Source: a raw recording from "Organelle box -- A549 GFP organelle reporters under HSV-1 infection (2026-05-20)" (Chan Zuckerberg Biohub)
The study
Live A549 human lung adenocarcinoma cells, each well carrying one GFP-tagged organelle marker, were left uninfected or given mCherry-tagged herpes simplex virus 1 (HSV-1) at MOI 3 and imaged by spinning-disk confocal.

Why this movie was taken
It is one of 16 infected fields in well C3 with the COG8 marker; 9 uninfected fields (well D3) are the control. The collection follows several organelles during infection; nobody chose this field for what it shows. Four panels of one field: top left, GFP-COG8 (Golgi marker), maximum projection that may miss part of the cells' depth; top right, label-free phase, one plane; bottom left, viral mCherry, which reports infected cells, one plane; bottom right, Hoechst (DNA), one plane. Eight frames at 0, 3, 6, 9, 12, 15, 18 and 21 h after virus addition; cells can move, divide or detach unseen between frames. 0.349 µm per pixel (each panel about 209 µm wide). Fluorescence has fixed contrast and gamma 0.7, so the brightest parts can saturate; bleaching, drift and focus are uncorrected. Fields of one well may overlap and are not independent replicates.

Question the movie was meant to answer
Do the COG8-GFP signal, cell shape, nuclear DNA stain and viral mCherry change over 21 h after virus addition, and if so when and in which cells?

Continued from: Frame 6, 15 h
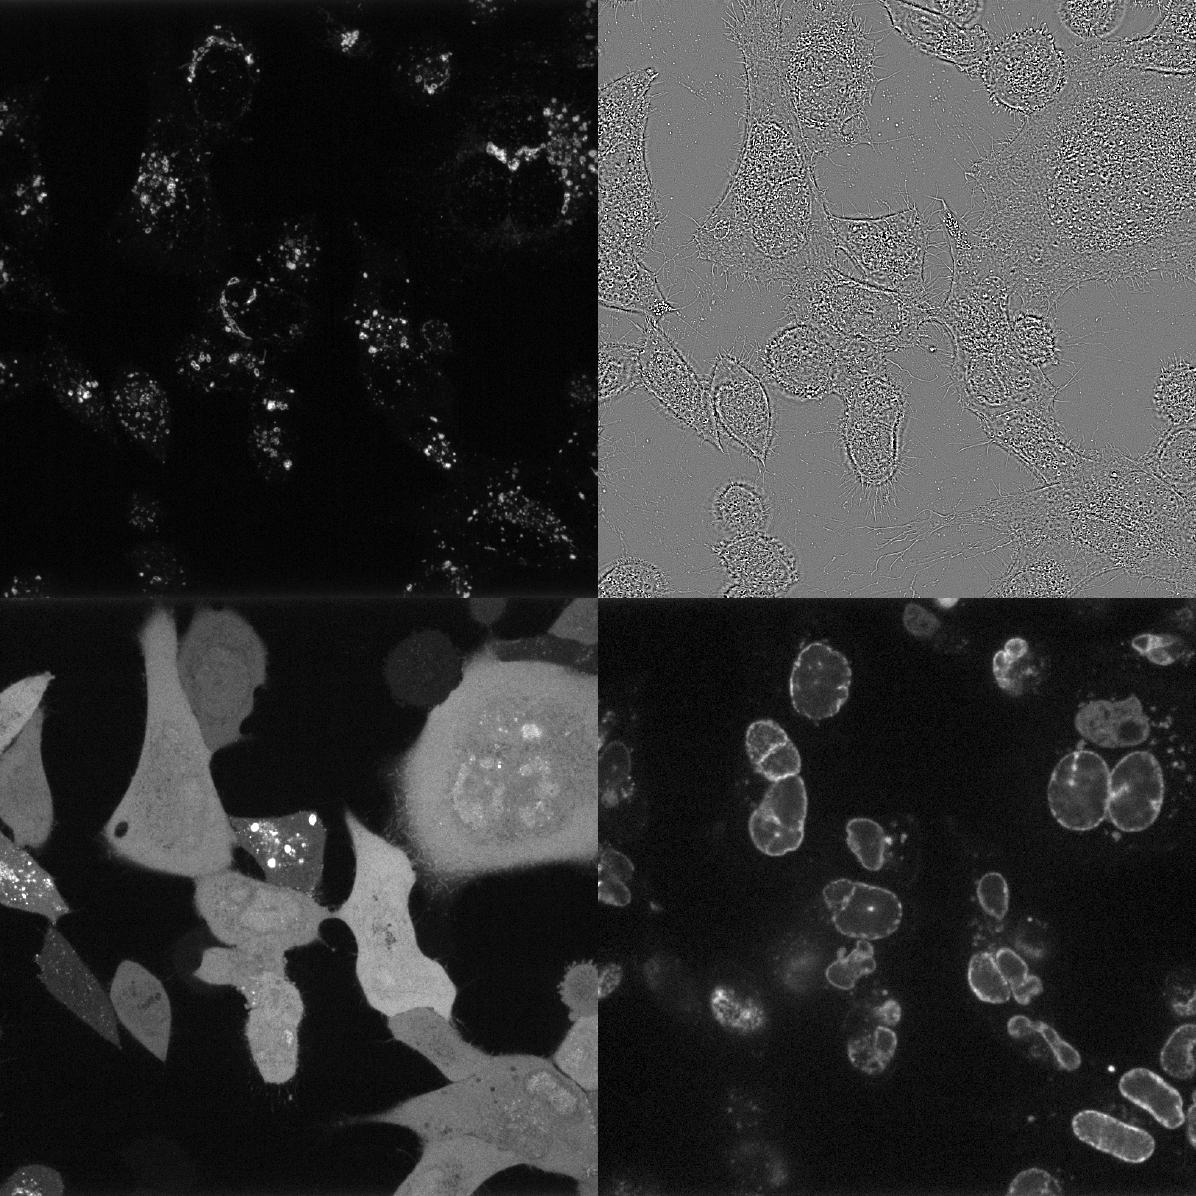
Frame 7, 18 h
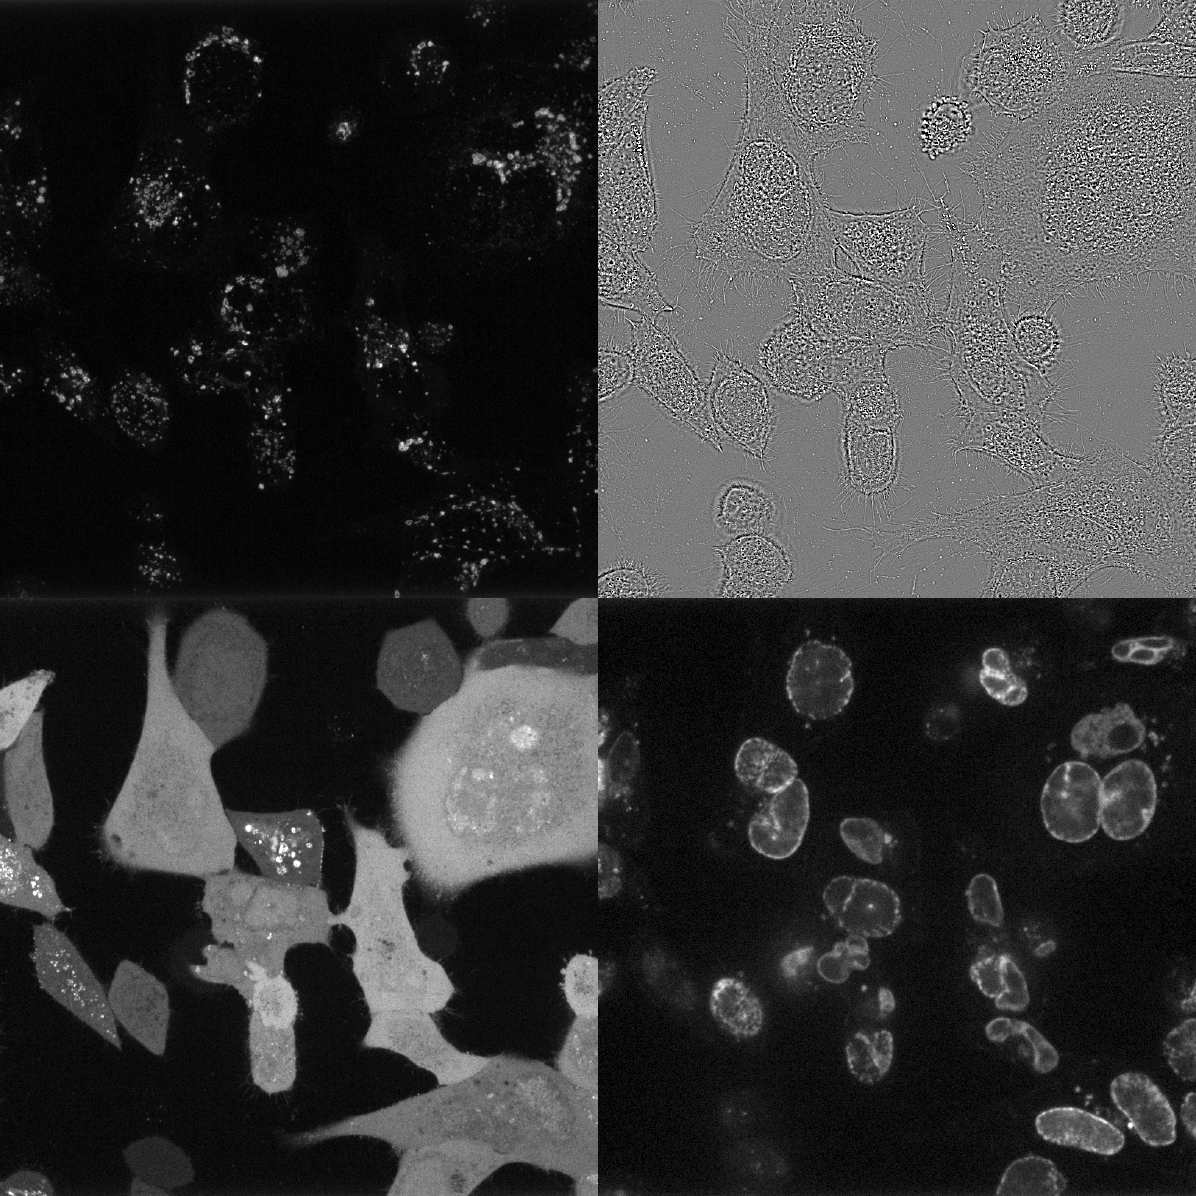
Infection keeps advancing in the late cells, while early-infected cells fragment their Golgi further. The former comparison cell now has clear mCherry with a few central puncta, and its chromatin is drawn into rimmed lobes. The spindle-shaped cell's small mCherry puncta become larger and brighter as its COG8 disperses further, and the faintly positive cell near the bottom edge roughly quadruples its displayed signal above background.

The perinuclear COG8 curves of the elongated and uppermost cells have broken into shorter pieces, but the pieces still line the nucleus, most clearly in the uppermost cell. Continuity is lost while the position is kept, so whatever holds these membranes near the nuclear envelope has not let go. In the giant cell, the mCherry patch in the hole of the third Hoechst-positive body has grown again, to about 50 µm². This fits a viral compartment excluding host chromatin.

The small punctate cell's mCherry bodies are again numerous and gathered centrally, which weakens my suggestion of progressive fusion; they are probably mobile or shifting through the plane.

One positive cell has contracted into a ragged, bright body over its neighbour. A nearly mCherry-negative cell is rounded and granular, perhaps dying, with its COG8 still gathered, so rounding still does not identify infection.

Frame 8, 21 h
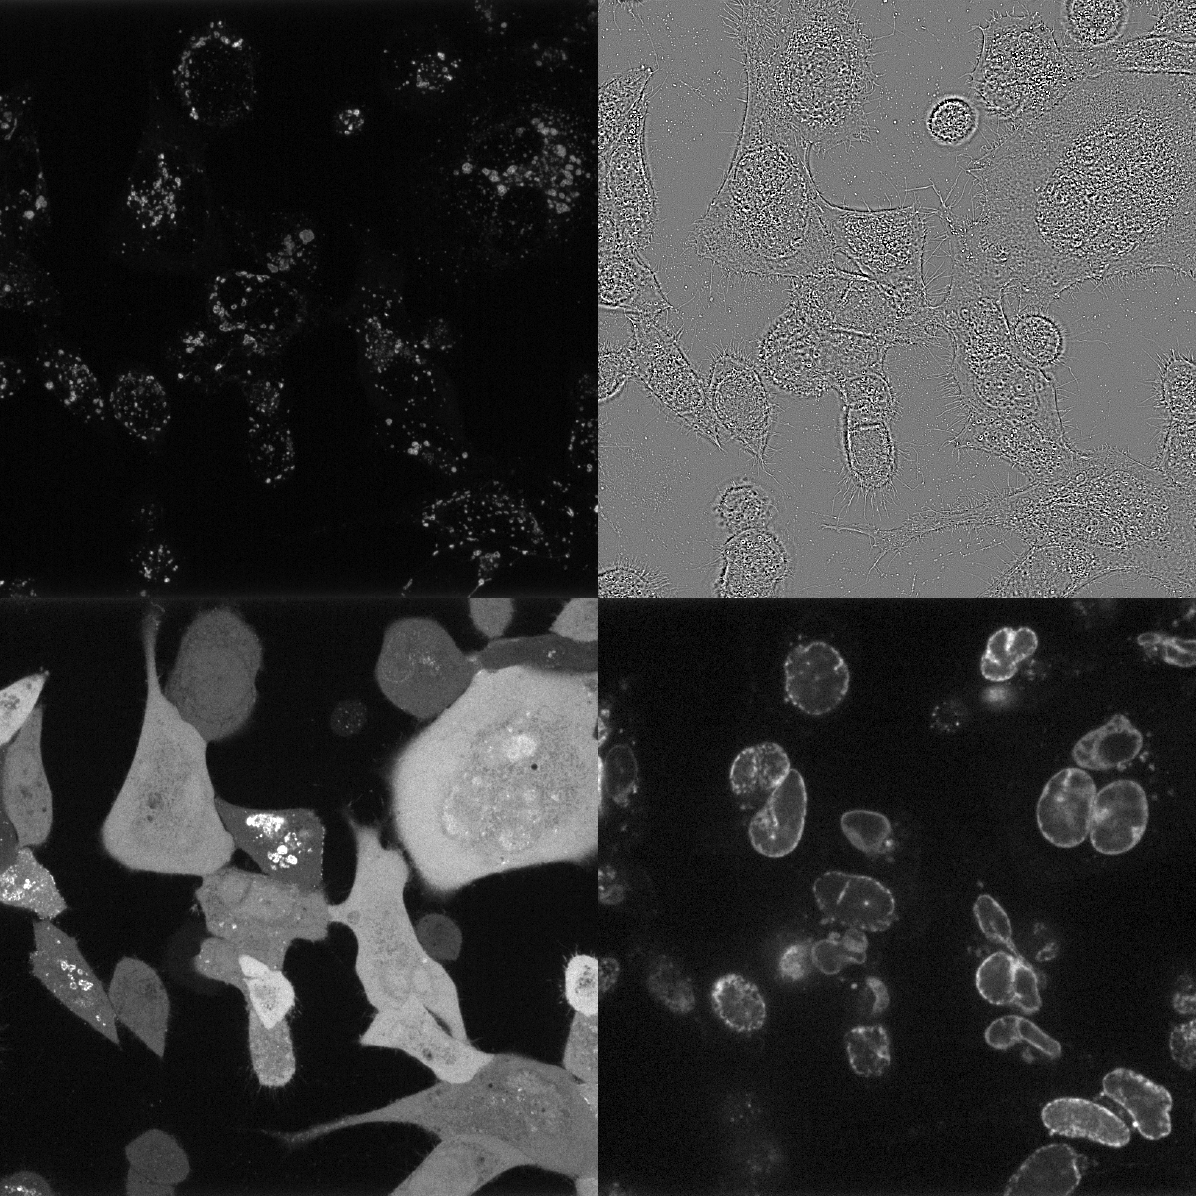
Late infection completes the breakdown of the giant cell's Golgi. Most of its COG8 had been in separate rounded pieces since 9 h; the last chain-like stretches, up to about 16 to 18 µm long at 18 h, have now shortened to about 10 µm or less, leaving rounded bodies scattered over the nuclei. This probably reflects collapse of the remaining ribbon organisation into swollen or clustered membranes. Its mCherry patch, now about 60 µm², still fills the hole in the third, more sharply rimmed Hoechst body.

The spindle-shaped cell's many mCherry dots have given way to fewer, ring-like bodies near its centre, and the small punctate cell's bodies have gathered into two dense clusters. Rings suggest mCherry on vesicle membranes or around enlarged endosomes or lysosomes, though a single plane cannot prove fusion. The former comparison cell keeps brightening and its chromatin forms hollow lobes.

The granular rounded cell is now a smooth sphere with faint mCherry and dim, speckled Hoechst, so late infection and death both remain possible. Most strongly positive cells stay attached: by 21 h, Golgi dispersal and chromatin margination are widespread without general detachment. Uninfected wells at 21 h keep compact Golgi clusters, unmarginated chromatin and a closed, denser sheet, so these changes go with the infected well rather than with time in culture or imaging.

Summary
Uninfected A549 cells keep the Golgi ribbon gathered beside the nucleus, probably by microtubules and dynein, and COG8 marks it as compact clusters at 0 h. After HSV-1 was added, the cells expressed viral mCherry asynchronously: one at 3 h, at least six by 6 h, more than ten by 9 h and most visible cells by 12 h. By 6 h, chromatin in the first positive cells had moved to the nuclear rim and into strands, consistent with viral replication compartments filling the nucleus; the uppermost cell's nucleus then doubled in section between 6 and 15 h, in line with the nuclear enlargement measured in other HSV-1 infections (PMC6832731). COG8 loosened in some cells by 6 h and from 9 h scattered into separate, often ring-shaped pieces. A late granular cell kept a fairly compact Golgi and textured chromatin at 12 h, then lost both by 15 h as its mCherry became clear; a cell near the bottom edge scattered its COG8 over the same interval as its mCherry appeared. The giant cell's Golgi opened at 9 h and its last chain-like stretches broke up between 18 and 21 h. The sheet retracted between 3 and 9 h, but most infected cells stayed attached to the end.

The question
Yes, all four change. mCherry rises from 3 h, steeply between 9 and 12 h, with late cells following at 12 to 21 h. Chromatin margination starts in positive cells at 6 h and is widespread by 12 h. COG8 breaks up from 3 h in the first positive cell and broadly from 9 h: separate pieces rise from about 75 to 300 in this field and similarly in two sister fields, but only to about 80 to 120 in three uninfected fields. Cell-free area grows from 3% to about 25% by 9 h, whereas uninfected sheets close. The changes therefore belong to the infected well. Retraction includes mCherry-negative cells, and one such cell had broken COG8 at 6 h, so reporter onset does not mark the start of the response. Gaps of 3 h blur the order, single-plane Hoechst and mCherry depend on focus, and one infected and one uninfected well cannot exclude well differences.

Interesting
First, COG8 in the elongated and uppermost cells formed thin arcs along the nucleus at 15 h, which broke by 18 h into pieces still lining it. HSV-1 reorganises microtubules (PMC2882321), so membranes may be held by perinuclear microtubules. I am moderately sure of the pattern but not the cause, because the uppermost cell already had an arc at 0 h and some uninfected cells have them too; imaging every 15 minutes with a live microtubule marker, with and without nocodazole, would test it.

Second, mCherry was mostly diffuse in many cells but strongly punctate in a few, with ring-like bodies in the spindle-shaped cell at 21 h. These could be envelopment sites, or lysosomes degrading viral protein. The difference is clear, its meaning uncertain; LysoTracker, a trans-Golgi marker and correlative electron microscopy would separate them.

Third, an mCherry patch occupied the hole in a third Hoechst-positive body of the giant cell from 12 to 21 h and grew from about 13 to 60 µm². Steady growth with about half the surrounding Hoechst fits an expanding viral compartment in an extra nucleus, or in an overlapping neighbour's. Confidence in the growth is good, in the identity low; z-stacks with lamin and ICP8 staining would decide.

